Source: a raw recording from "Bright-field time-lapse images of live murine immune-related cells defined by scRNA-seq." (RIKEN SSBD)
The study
The depositors filmed single live mouse cells in bright field, then isolated them with an automated cell picker and profiled each by single-cell RNA sequencing, which gave its type. One set covers three cell lines (T cell, leukemia, hematopoietic progenitor); the other covers primary peripheral blood mononuclear cells (CD4+ T, CD8+ T and B cells).

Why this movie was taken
It is one of many recordings pairing a cell's label-free appearance over time with its sequencing-defined type. This cell was typed as a primary CD4+ T cell. No treatment, stimulus or control is recorded; medium, temperature and substrate are unknown. Imaging was greyscale transmitted light, one focal plane, Nikon Ti2-E inverted microscope, 20x objective. There is no fluorescent marker: brightness is optical contrast and depends on focus. There are 30 frames, 1 min apart, 0 to 29 min. The single panel is a 32 x 32 µm crop, enlarged 4x to 0.08 µm per pixel, with fixed contrast and no frames dropped or averaged. The crop appears re-centred on the cell in each frame (inferred), so travel across the dish cannot be read, and surrounding objects may shift. Any other cell in view is of unknown type.

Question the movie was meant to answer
What do the shape, outline and internal bright-field texture of this CD4+ T cell look like over 29 min, and do they change?

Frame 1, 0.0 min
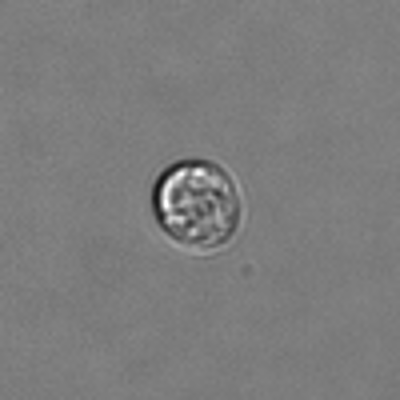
This CD4+ T cell is a helper lymphocyte taken from blood, and it starts the recording rounded and apparently at rest. At about 7 µm across, it matches the size known for resting mouse lymphocytes; activated blasts are usually larger. In such cells a nucleus packed with condensed chromatin fills most of the volume, leaving a thin shell of cytoplasm with a few mitochondria and lysosomes. Beneath the membrane, a contractile actin-myosin cortex, with ERM proteins tying actin to the membrane, keeps the cell round and supports short microvilli too fine to resolve here. When chemokine, adhesion or antigen-receptor signals arrive, T cells can polarise within minutes, with an actin-rich front and a trailing uropod.

Here the smooth, nearly circular outline shows no front, uropod or bleb, so cortical tension is probably even around the cell. The coarse interior mottling probably combines chromatin clumps and overlying organelles, which unlabelled bright field cannot separate; the stronger contrast along one side may be partly optical. The sharp, unbroken edge suggests an intact membrane. No neighbouring cell is in view and no stimulus is recorded, so the movie asks whether this cell stays round or remodels its cortex and interior over 29 minutes.

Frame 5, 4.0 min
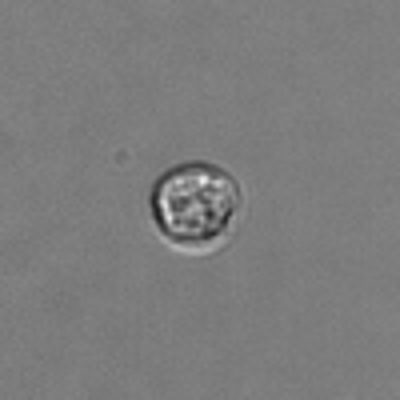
The T cell stays round and polarises in no lasting way, but its shape and interior are not static. Its outline bulges slightly on one side at 1 min, regains a rounder form, and by 4 min is a little broader with one flattened flank. These shallow, reversible deformations fit a cortex whose actin-myosin tension fluctuates locally, although tilting of a slightly non-spherical cell would look similar. No front or uropod becomes established.

The interior mottling rearranges so much that few features can be followed from one minute to the next. Chromatin domains in interphase nuclei generally move only slowly, so wholesale reshuffling within a minute more likely reflects the cell or its nucleus turning, organelles moving, or focus shifting. The strong contrast stays on the same side through 3 min while the texture changes, favouring an optical origin over a fixed cell structure. The continuous edge and similar size give no sign of swelling or membrane rupture.

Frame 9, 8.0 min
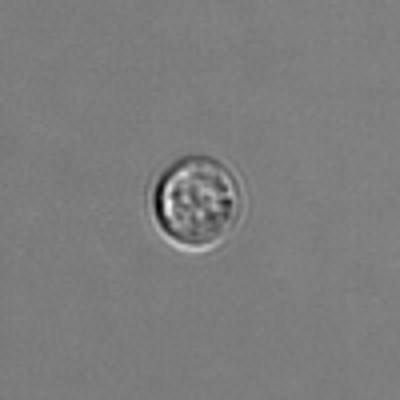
The T cell recovers the flattened flank seen at 4 min and returns to a nearly circular outline by 8 min, passing through a slanted oval at 5 min and a slightly taller form at 7 min. Such quick recovery is expected of an elastic, tensioned cortex and does not suggest the start of polarisation. A smooth, thin margin shows outside the mottled interior on one flank at 6 min. It may be organelle-poor cytoplasm beside an off-centre nucleus, or a shallow bulge, but it does not grow into a front or bleb.

The interior is again reshuffled at every minute. A small particle that was beside the cell moves several micrometres per minute relative to it and is gone by 7 min, so the cell, the particle or both are drifting. A weakly attached cell that drifts could also roll, which would explain both the changing texture and the changing profile. The strong contrast stays on the same side throughout, further supporting an optical origin.

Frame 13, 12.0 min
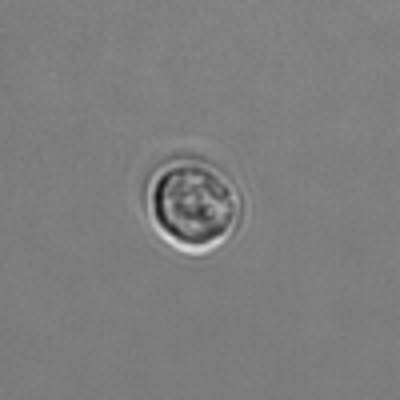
The T cell still keeps a compact, nearly round body, but by 12 min its profile has become a slightly angular oval. It is close to circular at 8 and 9 min, has an uneven shoulder on one flank at 10 min, is rounder again at 11 min, then flattens obliquely on that side. Local variation in cortical tension or a turn of a slightly non-spherical cell could each produce this, and one frame cannot show whether it will last.

At 11 min a faint arc appears 1–2 µm outside the cell's upper edge, and it is clearer at 12 min. It lies on one side only, whereas fringes from a defocused round cell encircle it more evenly, and the bright rim had already thickened at 10 min, so a shift in depth alone explains it poorly. The cell may have a thin or out-of-focus membrane lobe there, but the edge of another round cell lying above or below, or a displaced second image of this one, could look the same. The arc therefore does not establish a protrusion. The mottling keeps rearranging each minute, and nothing suggests swelling or loss of membrane integrity.

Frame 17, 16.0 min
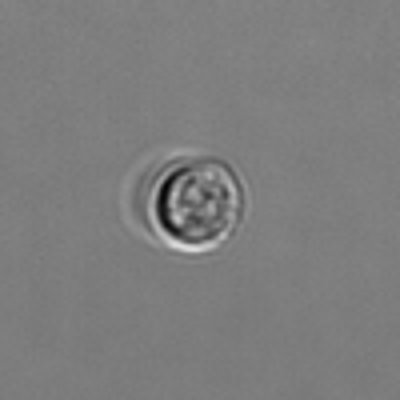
The CD4+ T cell keeps a compact body, while a second curved edge beside it becomes clearer without yet proving that the cell has protruded. The faint arc reaches around the upper left flank at 13 min, weakens at 14 min, and returns at 15 and 16 min as a crescent about 2 µm beyond the body at its widest. By 16 min it follows part of a circle roughly 3.8 µm in radius, as large as a whole lymphocyte outline and centred more than 1 µm to one side of the body. A local bleb would normally bulge with a tighter curve, so a second round outline overlapping the cell now fits better. That could be another lymphocyte lying above or below, or this cell imaged twice in different positions; in a CD8+ T-cell recording from the same set, a similar faint crescent sharpens into a complete second mottled disc. A broad, shallow, organelle-free lobe or an out-of-focus actin-driven sheet remains possible.

The angular body lasts through 13 min and rounds up by 14 min, consistent with cortical recoil or turning. A bright inner band at 13 and 14 min, much weaker by 15 min, could be cytoplasm beside a shifting nucleus or lensing at the edge. No uropod or elongation accompanies the crescent, so polarisation is not established.

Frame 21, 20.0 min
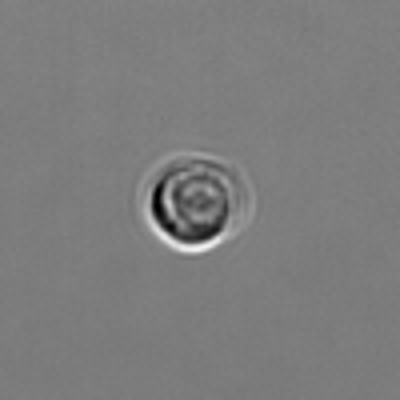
The T cell shows displaced curved margins on changing flanks, but they need not be its own protrusions, and it commits to no front. The crescent on the left flank at 16 min is gone by 17 min, when a narrower margin lines the opposite side. A fringe returns over the upper left by 18 min, widens to about 2 µm at 19 min, and shrinks by 20 min as a faint margin widens on the right. Because margins also appear opposite the strongest edge contrast, a lopsided halo is unlikely.

The 19 min margin follows a circle about 3.6 µm in radius, again the size of a whole lymphocyte. Blebs in Arp3-depleted mouse cytotoxic T cells average only about 3 µm across, swelling over some 19 s and retracting over 32 s, and control cells there had none (PMC7028084). A second round cell moving over or under this one, or two displaced images of one moving cell, therefore fits better than successive blebs. A rolling cell carrying one broad lobe is still possible.

The body becomes oblique at 18 min, slightly pointed at 19 min and rounder at 20 min. The concentric interior at 20 min may outline an off-centre nucleus, but overlapping outlines or defocus can also make rings. No uropod appears.

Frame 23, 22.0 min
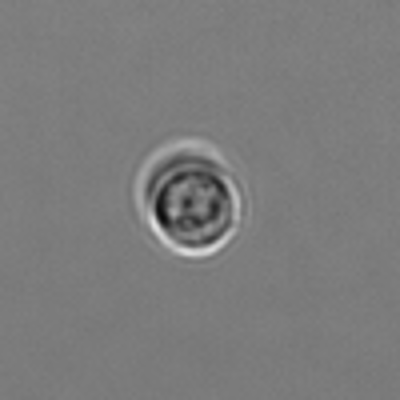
The T cell shows its broadest margin yet at the upper left, more likely the edge of a second round outline than a bleb swelling from its cortex. The right-hand margin of 20 min narrows by 21 min and is only a faint fringe by 22 min, while the upper-left margin strengthens and then stands out by about 2 µm. It ends at a distinct shoulder and the body beneath stays sharply outlined, so the margin is a real second edge and not a halo.

That edge follows a circle about 3.8 µm in radius, almost as large as the cell's own outline. Such a shoulder is expected where the outlines of two overlapping discs cross, whether the second is another lymphocyte or this cell imaged again after moving. A bleb would form if the membrane detached from its cortex and internal pressure drove organelle-poor cytoplasm outward; one spreading across nearly half the cell would be needed here, and it cannot be ruled out.

The body stays round, without a uropod, shrinkage that can be separated from focus, or fragmentation. Polarisation is not established. Nothing specifically indicates apoptosis, but bright field alone cannot exclude its early stages.

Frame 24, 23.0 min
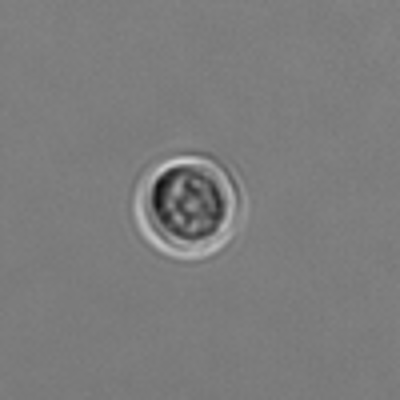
The T cell again keeps one compact mottled body while the edge beside it changes flank within a minute. The broad upper-left margin has gone and that flank is a smooth, tight edge. A narrower margin, roughly 1.5 µm deep, now wraps the lower left and underside, where the body edge was sharp at 22 min. Its outer edge follows a circle close to 4 µm in radius. A second round outline that has shifted relative to the body would produce this exchange without any change in the membrane. Retraction of one bleb and growth of another, or a rolling cell carrying a broad lobe, would look similar at this frame rate, and the wholly rearranged interior keeps rolling plausible.

The mottled body looks slightly smaller and lies off-centre within the outer outline. This fits two overlapping outlines, or a nucleus displaced to one side with organelle-poor cytoplasm opposite, although a focus change could also alter its apparent size. The rapid exchange argues against a stable leading edge. The outline stays continuous, with no uropod or fragmentation.

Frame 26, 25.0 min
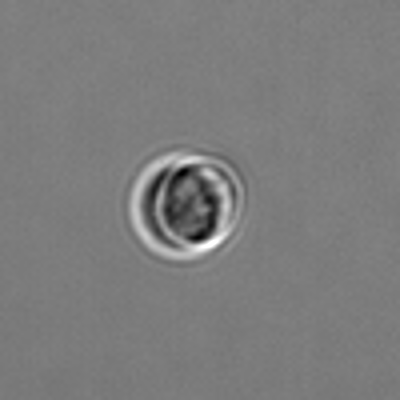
The T cell at 25 min looks like one of two overlapping round bodies, which weakens the case that it has extruded a bleb. The lower-left margin of 23 min has almost gone by 24 min, when the cell is a compact circle with only a faint fringe at upper right. By 25 min a broad crescent, about 2 µm deep, covers the whole left flank. The crescent's strong outer edge follows a circle about 3.9 µm in radius, and the far side of that circle coincides with the bright band on the opposite side of the mottled region. Two rims are therefore visible on both flanks, as expected when two lymphocyte-sized discs overlap and not when a lobe swells from one side.

The second disc could be another cell above or below, nearly hidden when the two align, as at 24 min, or this same cell imaged again after it moved. A very broad bleb, lifted off the cortex by internal pressure, remains a weaker alternative. The mottled region has become a narrower oval, which the lens-shaped overlap of two discs would explain without any squeezing or turning of the nucleus. The outline stays continuous, and no uropod forms.

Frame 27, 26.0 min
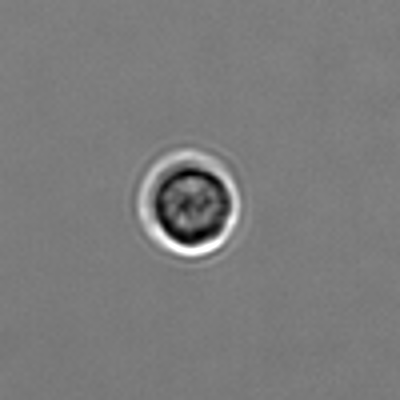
The T cell is compact again at 26 min, and the broad left-hand crescent has gone within a minute. Only a shallow, faintly shaded margin, a little over 1 µm deep, remains around the top and upper left. If two round outlines were overlapping at 25 min, they have simply come back nearly into line, leaving this margin where they still differ. If the crescent was a bleb, actin and myosin would have had to reassemble under its membrane and draw almost all of it back within a minute. Blebs in Arp3-depleted mouse cytotoxic T cells can retract that fast, over about 32 s, but are smaller, at about 3 µm across (PMC7028084).

A lobe rolled to lie above or below the body would also give this nearly concentric view. Whatever its source, a margin that repeatedly vanishes between frames is not a stable leading edge. The mottled region, a narrow oval at 25 min, is now almost round, which realignment of overlapping outlines explains more simply than brief squeezing of the nucleus; a non-spherical nucleus seen from another side is also possible. The outline stays continuous, and no uropod or fragmentation appears.

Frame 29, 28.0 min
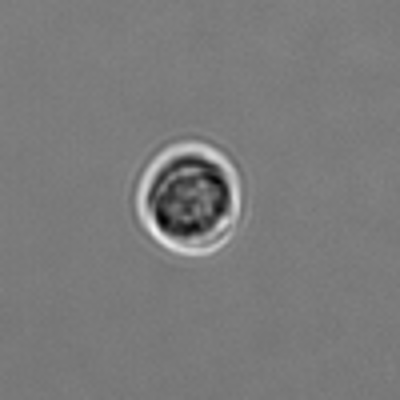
The T cell now has margins on two nearly opposite flanks at once, a pattern that two slightly displaced round outlines produce naturally. The shallow margin left at the upper left at 26 min persists: it darkens over the top by 27 min, and by 28 min it is a band about 1 µm deep, with its own dark outer edge separated from the mottled body by a bright line. A second margin, only hinted at in the lower right at 27 min, is distinct there by 28 min, and the cell has become a slightly taller oval.

The upper band follows a circle about 3.7 µm in radius, and two rims can be separated on the opposite side. If one lymphocyte-sized disc is displaced upward and the other downward, each projects on its own side, whether they are two cells or two images of one. Two blebs present together, each opening where membrane has lifted off the cortex, would need a coincidence of position; a broad lobe lying above or below the body could also show on both sides. The stronger shading may reflect thicker cytoplasm, overlap or a focus shift. The continuous outline and lack of a uropod still argue against rupture or established polarity.

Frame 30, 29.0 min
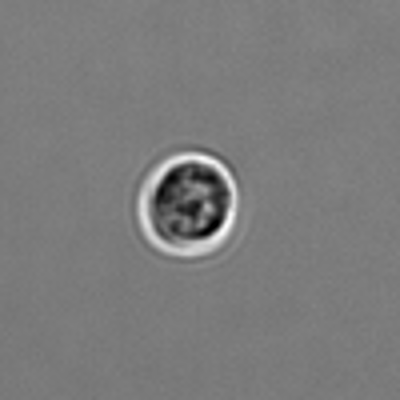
The T cell ends the recording compact and nearly round, having lost both margins of 28 min within a minute. The dark-edged band over the top has gone and the outline there has drawn in by a little under 1 µm, while the separate lower-right layer has merged into a plain bright rim. Two overlapping outlines returning to register would remove both margins together, as seen. If they were blebs, actin and myosin would have had to pull in both at the same time. Only a thickened rim and faint lines at the lower left remain, which could be a small residual displacement, a last shallow fold or defocus.

The mottled region is again rounder and slightly larger, filling most of the outline. This fits the realignment, although a flattened nucleus or body turned to another face, with a lobe now hidden above or below, is not excluded.

Over 29 minutes the cell went from shallow deformations to recurrent displaced margins, faint from 11 min and strongest after about 16 min. Their whole-cell curvature makes an overlapping second outline more likely than repeated blebbing. The cell formed no lasting front or uropod and shows no sign of rupture or fragmentation, so no activation response is evident.

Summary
A resting lymphocyte is mostly nucleus within a thin shell of cytoplasm, held round by a contractile actin-myosin cortex. This CD4+ T cell began as a smooth, nearly round body about 7 µm across. From 1 to 10 min it made only shallow, reversible deformations, as a tensioned cortex or a turning, slightly uneven cell would. A faint one-sided arc appeared outside the body at 11–12 min and became a crescent by 15–16 min. From 17 min margins came and went on different flanks, most clearly at 19, 22, 25 and 28 min. These edges follow circles 3.6–3.9 µm in radius, as large as a whole lymphocyte, and at 25 and 28 min two rims can be seen on the side opposite the crescent. An overlapping second round outline, either another cell or a displaced second image of this one, therefore explains them better than blebs. Blebs in Arp3-depleted mouse cytotoxic T cells average about 3 µm across (PMC7028084). A very broad lobe on a rolling cell remains possible. The cell ended compact at 29 min, without a lasting front, uropod, rupture or fragmentation.

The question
The movie answers this partly. The T cell has a compact, nearly round body with a continuous outline and coarse mottling, and its appearance does change. The outline is smooth at 0 min, carries extra margins at 19, 22, 25 and 28 min, and is nearly round again at 29 min. The mottling differs at almost every minute, so no lasting internal pattern can be assigned to this cell. The rim goes from dark-edged at 0 min to thick and bright at 29 min, which suggests drifting focus, so texture changes and apparent growth of the outline are weak evidence. After about 11 min, the outline cannot be safely assigned to this cell alone. One focal plane cannot separate remodelling, rolling and overlap, and one cell cannot define CD4+ T cells.

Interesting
1. The crescents have whole-cell curvature. In a CD8+ T-cell recording from the same set a similar crescent resolves into a complete second mottled disc, and a B-cell recording shows crescents of the same radius. A second lymphocyte may be passing over or under, or two images of one moving cell may have been combined. The background grain favours the second: here it weakens by about a third by 19–21 min and partly recovers, and in the CD8+ recording it falls by about a quarter when the two discs are near equal, close to what averaging two images predicts. Confidence is moderate for a second outline and low for its source. The raw focal planes, with a nuclear dye to count cells, would decide.

2. The cell might still bleb. Another CD4+ T cell in the set kept a round outline at first and later broke into small, sharply bounded lobes, unlike the broad arcs here. Confidence that this cell blebbed is low. Imaging membrane and F-actin every second, with and without a myosin inhibitor, would test it: blebs should start without actin and become rarer.

3. The mottled region became a narrow oval at 25 min and was almost round at 26 min. The lens-shaped overlap of two discs is the simplest explanation; the nucleus may instead be displaced, squeezed or turning. Confidence in any nuclear change is low. A DNA dye with fast 3D imaging, plus surface beads to track rolling, would separate these.

